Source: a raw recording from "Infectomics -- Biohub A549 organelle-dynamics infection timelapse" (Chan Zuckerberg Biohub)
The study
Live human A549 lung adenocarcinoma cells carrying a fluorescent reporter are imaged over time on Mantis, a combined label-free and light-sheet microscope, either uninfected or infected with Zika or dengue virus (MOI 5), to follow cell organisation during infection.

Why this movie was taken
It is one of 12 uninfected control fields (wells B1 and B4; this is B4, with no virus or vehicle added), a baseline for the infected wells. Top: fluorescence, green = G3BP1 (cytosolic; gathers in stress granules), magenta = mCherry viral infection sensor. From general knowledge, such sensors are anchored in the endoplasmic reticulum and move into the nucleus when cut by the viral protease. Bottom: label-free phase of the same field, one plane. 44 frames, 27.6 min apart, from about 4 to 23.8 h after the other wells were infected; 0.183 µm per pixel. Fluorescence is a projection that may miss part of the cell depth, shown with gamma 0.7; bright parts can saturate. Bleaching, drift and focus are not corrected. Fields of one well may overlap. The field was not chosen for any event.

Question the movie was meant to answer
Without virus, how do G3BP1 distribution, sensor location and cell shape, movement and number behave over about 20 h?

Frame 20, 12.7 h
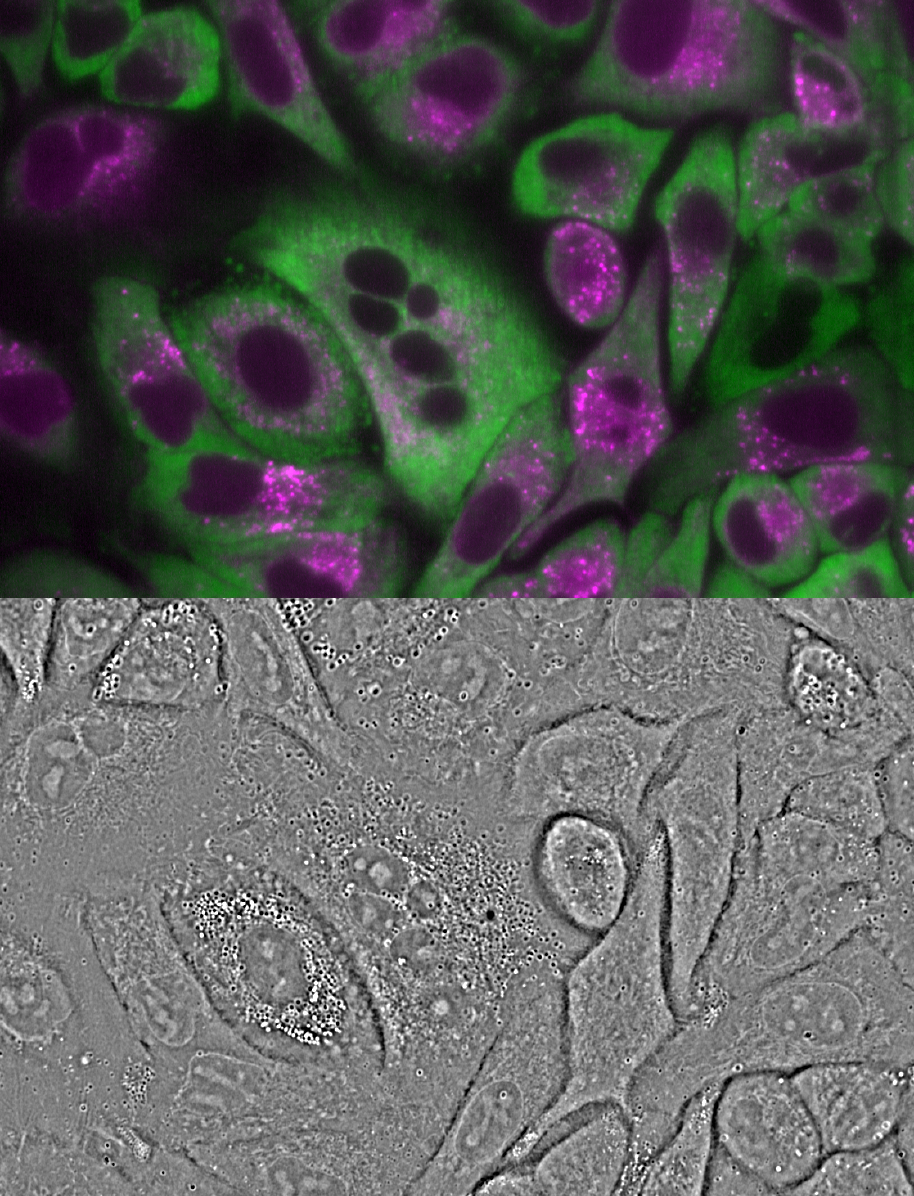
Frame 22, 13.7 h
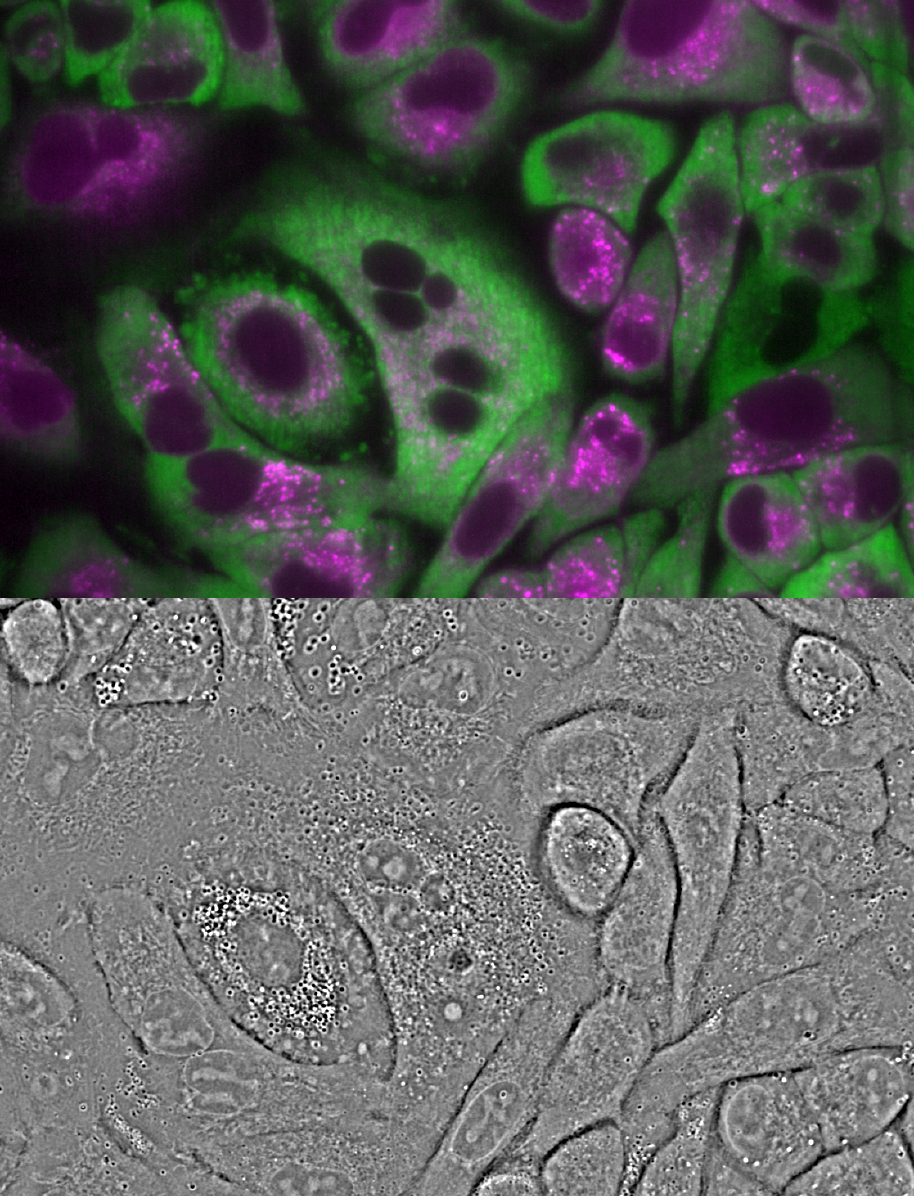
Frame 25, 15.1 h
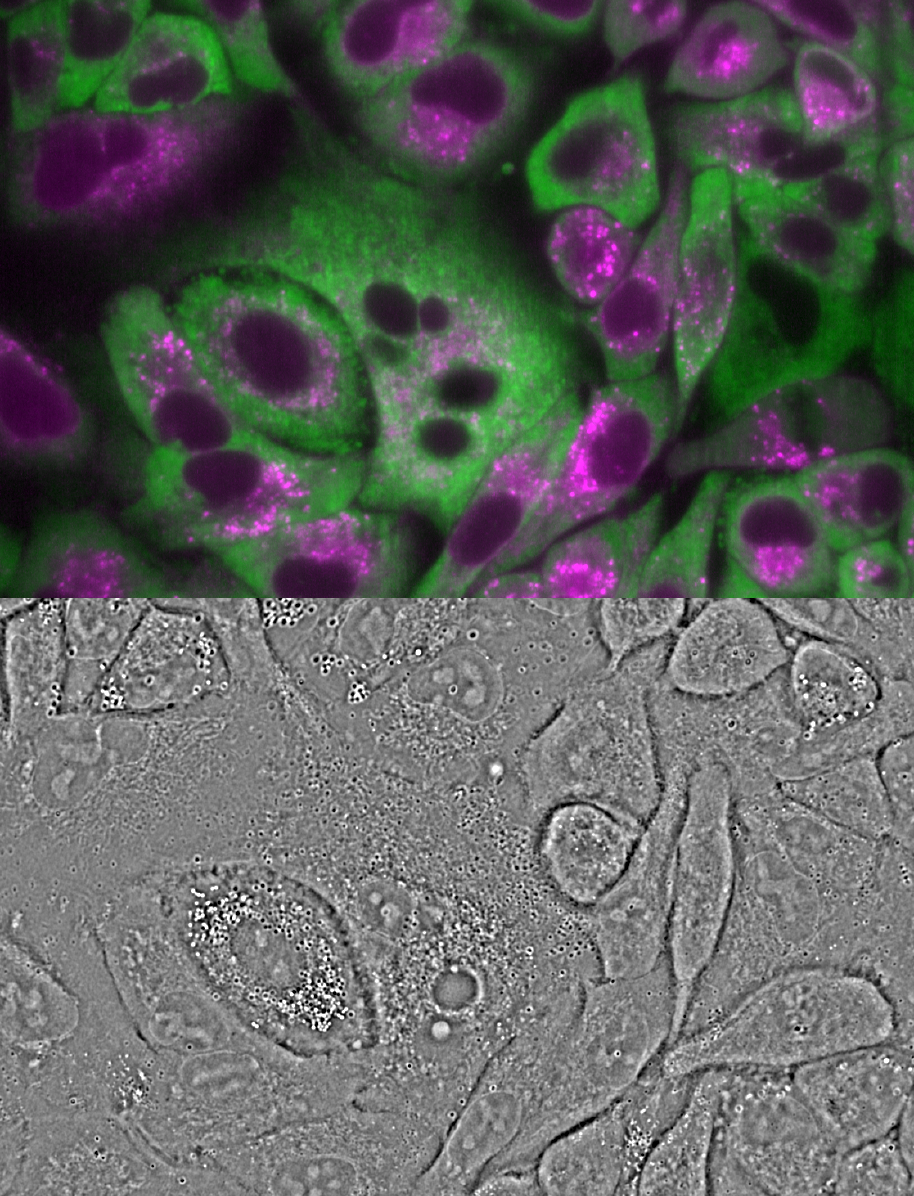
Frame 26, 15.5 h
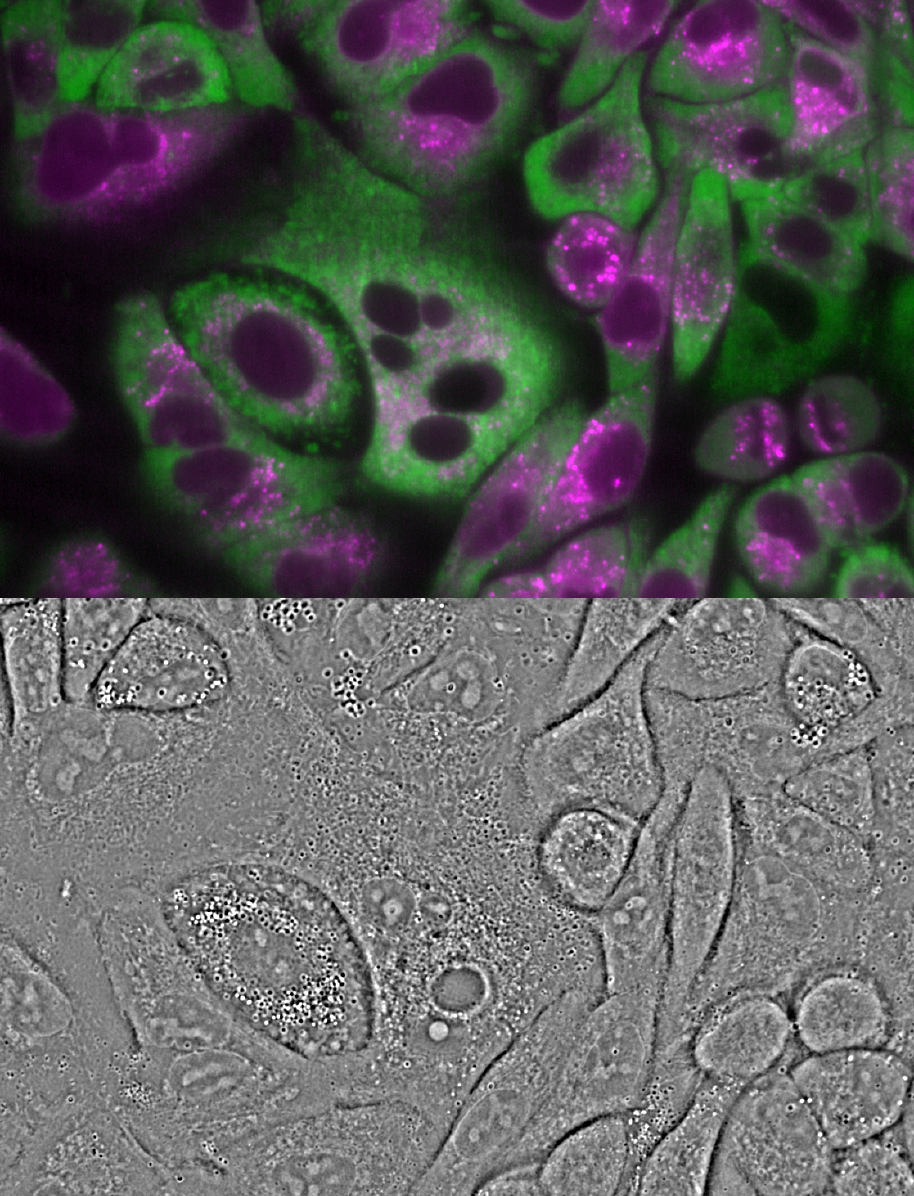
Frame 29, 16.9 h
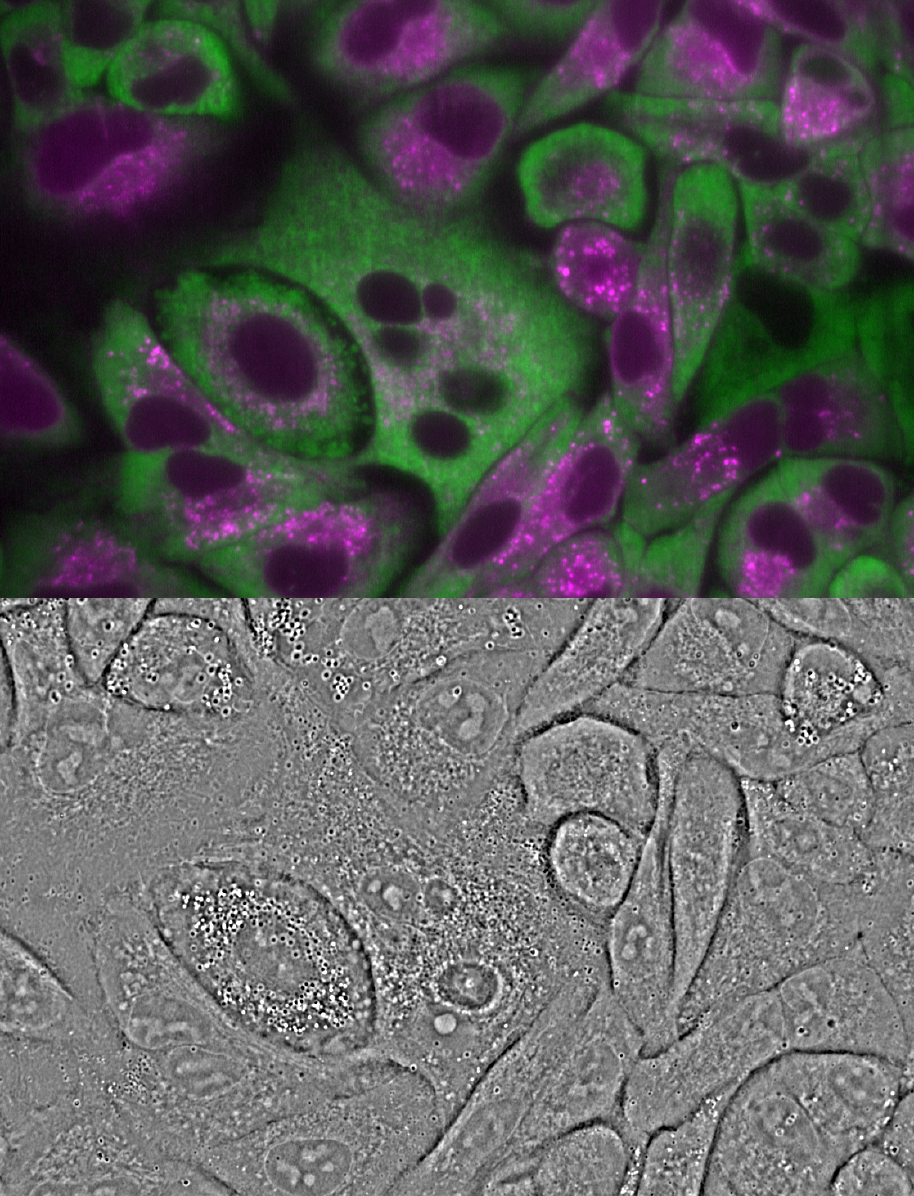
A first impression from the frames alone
One of five nuclei in a living cell is overtaken by a swelling vacuole and does not reappear. Seen: a profile with a nucleolus until 13.2 h gains a dark granular body at 13.7 h. The body becomes a smooth vacuole that swells to about 10 µm by 16.4 h, while sensor over the profile falls. The rim then wrinkles, G3BP1 signal returns from 16.9 h, and the body is gone from phase by 18.3 h. Four clear G3BP1-free nuclei remain and the cell keeps moving. Known: nuclei can rupture and be repaired, and parts of nuclei can be degraded by autophagy. Inference: a whole nucleus may have been selectively lost, by fluid accumulating inside or between its membranes, by compression and rupture, or by breakdown in a lysosomal compartment. The slow swelling and faster collapse, confined to one nucleus in a shared cytoplasm, suggest a local trigger. A cytoplasmic vacuole covering a nucleus that then moved out of depth would look similar.

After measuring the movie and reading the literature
Vacuole swells beside one nucleus, then collapses
In one uninfected giant cell with five nuclei, a clear bubble swelled against one nucleus over about three hours and collapsed; faint bodies left at the site mean we cannot tell whether that nucleus was lost, broken, or only moved out of view.

What decides this case, a z-stack or a DNA or lamin marker, is not in these files, so loss of the nucleus can be neither shown nor excluded. The event is one nucleus of five, in one cell.

An uninfected A549 giant cell carries five nuclei. One is visible with its nucleolus until about 13.2 h. At 13.7 h a dark granular body of about 5 µm appears in its profile, becomes a smooth disc and reaches about 10-12 µm by 16.4 h. The disc is emptier than a nucleus in both channels and almost featureless in phase. At 16.9-17.8 h it wrinkles and both signals rise above nuclear level; by 18.3 h it is gone. Neighbouring nuclei keep their levels, and phase and fluorescence agree, so projection or focus did not produce the disc. Projection could, however, superimpose a vacuole lying above or below a nucleus, and could hide a nucleus afterwards.

Was the nucleus overtaken? Not wholly, at first. Beside the disc lies a crescent with the sensor level of a nucleus. Blur of the vacuole edge would give less sensor than observed in 5 of 5 frames (23-27), while the opposite edge behaves as such blur. The simplest inference is a nucleus pushed aside. Against this, the crescent is almost gone at frame 28, just before collapse.

Did it disappear? Two dim G3BP1-poor bodies remain to the end; the larger grows to about 50-55 µm² against 73 µm² for the original profile. But it holds more sensor than a hidden nucleus should, in 8 of 8 frames, and shows no nucleolus, so it may be membrane-rich remains; the test was unreliable on a known nucleus. That known case matters: the lower nucleus of the same cell fades from phase and fluorescence, then is clear again with its nucleolus by 11.8-12.7 h. Absence from view is thus weak evidence of loss.

No second case was found in five other movies, but only sampled frames and an unspecific detector were used, so absence is not established.

The record does not mention it; no paper was found. The nearest paper opened describes an induced vacuole indenting the nucleus (PMC7917763); drug-induced vacuoles in A549 are also known (PMC9267113). New here is only a single spontaneous, transient example at one of several nuclei.

I put persistence of the nucleus, displaced or reshaped, at 50%, a broken or shrunken remnant at 25% and complete destruction at 12%. Cause and mechanism are untested. The archive's 3D phase volume could settle it.

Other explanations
1. Nucleus broken into pieces or left as a shrunken remnant, about 25%. For: two separate bodies, extra sensor in the larger (8 of 8 frames), nucleolus not seen again. Against: no DNA or envelope marker; partial depth can mimic pieces; the larger body roughly doubles in area.
2. Whole nucleus destroyed (rupture, dissolution or lysosomal breakdown), about 12%. For: no clear fifth nucleus in 13 of 13 late frames; crescent fading at frame 28. Against: crescent at nuclear level in frames 23-27, dim bodies later, and the lower nucleus that faded and returned.
3. Engulfed cell or debris as the vacuole's origin, about 5%. For: dark granular start. Against: no entry seen, lumen becomes smooth.
4. Something else, or the late bodies unrelated to the nucleus, about 7%.
5. Pure artefact of drift, focus, splice, scaling or projection for the disc itself, about 1%: it has a rim in single-plane phase and a matching hole in fluorescence over about 10 frames, with neighbouring nuclei keeping their levels.
Separate question, location of the vacuole: perinuclear space or inside the nucleus rather than cytoplasm, about 25%; a projection plus one phase plane cannot separate them.

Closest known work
Nearest opened: PMC7917763 (passages). A plant extract plus light gives a large perinuclear 'nuclear associated vacuole' in human cells (clear zones also in A549), indenting the nucleus and altering lamin A/C at the junction; the authors set it apart from nucleophagy. Same: large clear vacuole against a nucleus. Differs: induced; not one nucleus among several; no swelling-and-collapse course in the passages read. Left as new: a spontaneous, transient vacuole at one of five nuclei in untreated cells, seen once.
PMC10264389 (opened, passages): reversible outer nuclear membrane swelling under ER stress. Differs: gap up to 120 nm, not 10 µm.
PMC9267113 (opened, passages): drug-induced macropinosome-derived vacuoles in A549; notes vacuolation can be transient. Differs: drug, cytoplasm filled, cell death.
PMC11542918 (search entry and one passage): giant single vacuole by a macropinocytosis-like process; differs: MCF-10A, actin disrupted, suspended.
PMC7948989, PMC8762222 and PMC6460388: search entries only; senescent-cell macropinocytic vacuoles, nucleophagy reviews.

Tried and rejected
First detector crashed; repaired, it caught the known case in only one frame, so its near-silence elsewhere is not counted. Second detector: 4 frames of the known case, many false hits. Segmenting the late bodies failed in a check (found in 1 of 13 frames); replaced by local-minimum tracking. Red threshold at frames 18-19 in a check also flagged false 'vacuole' pixels because the reference nucleus was hidden. The idea that the collapsed space returns to nuclear level was rejected: G3BP1 is about 2-4 times other nuclei at frames 29-31. The idea that the late body is simply a hidden intact nucleus was tested and not confirmed (sensor too high in 8 of 8 frames).

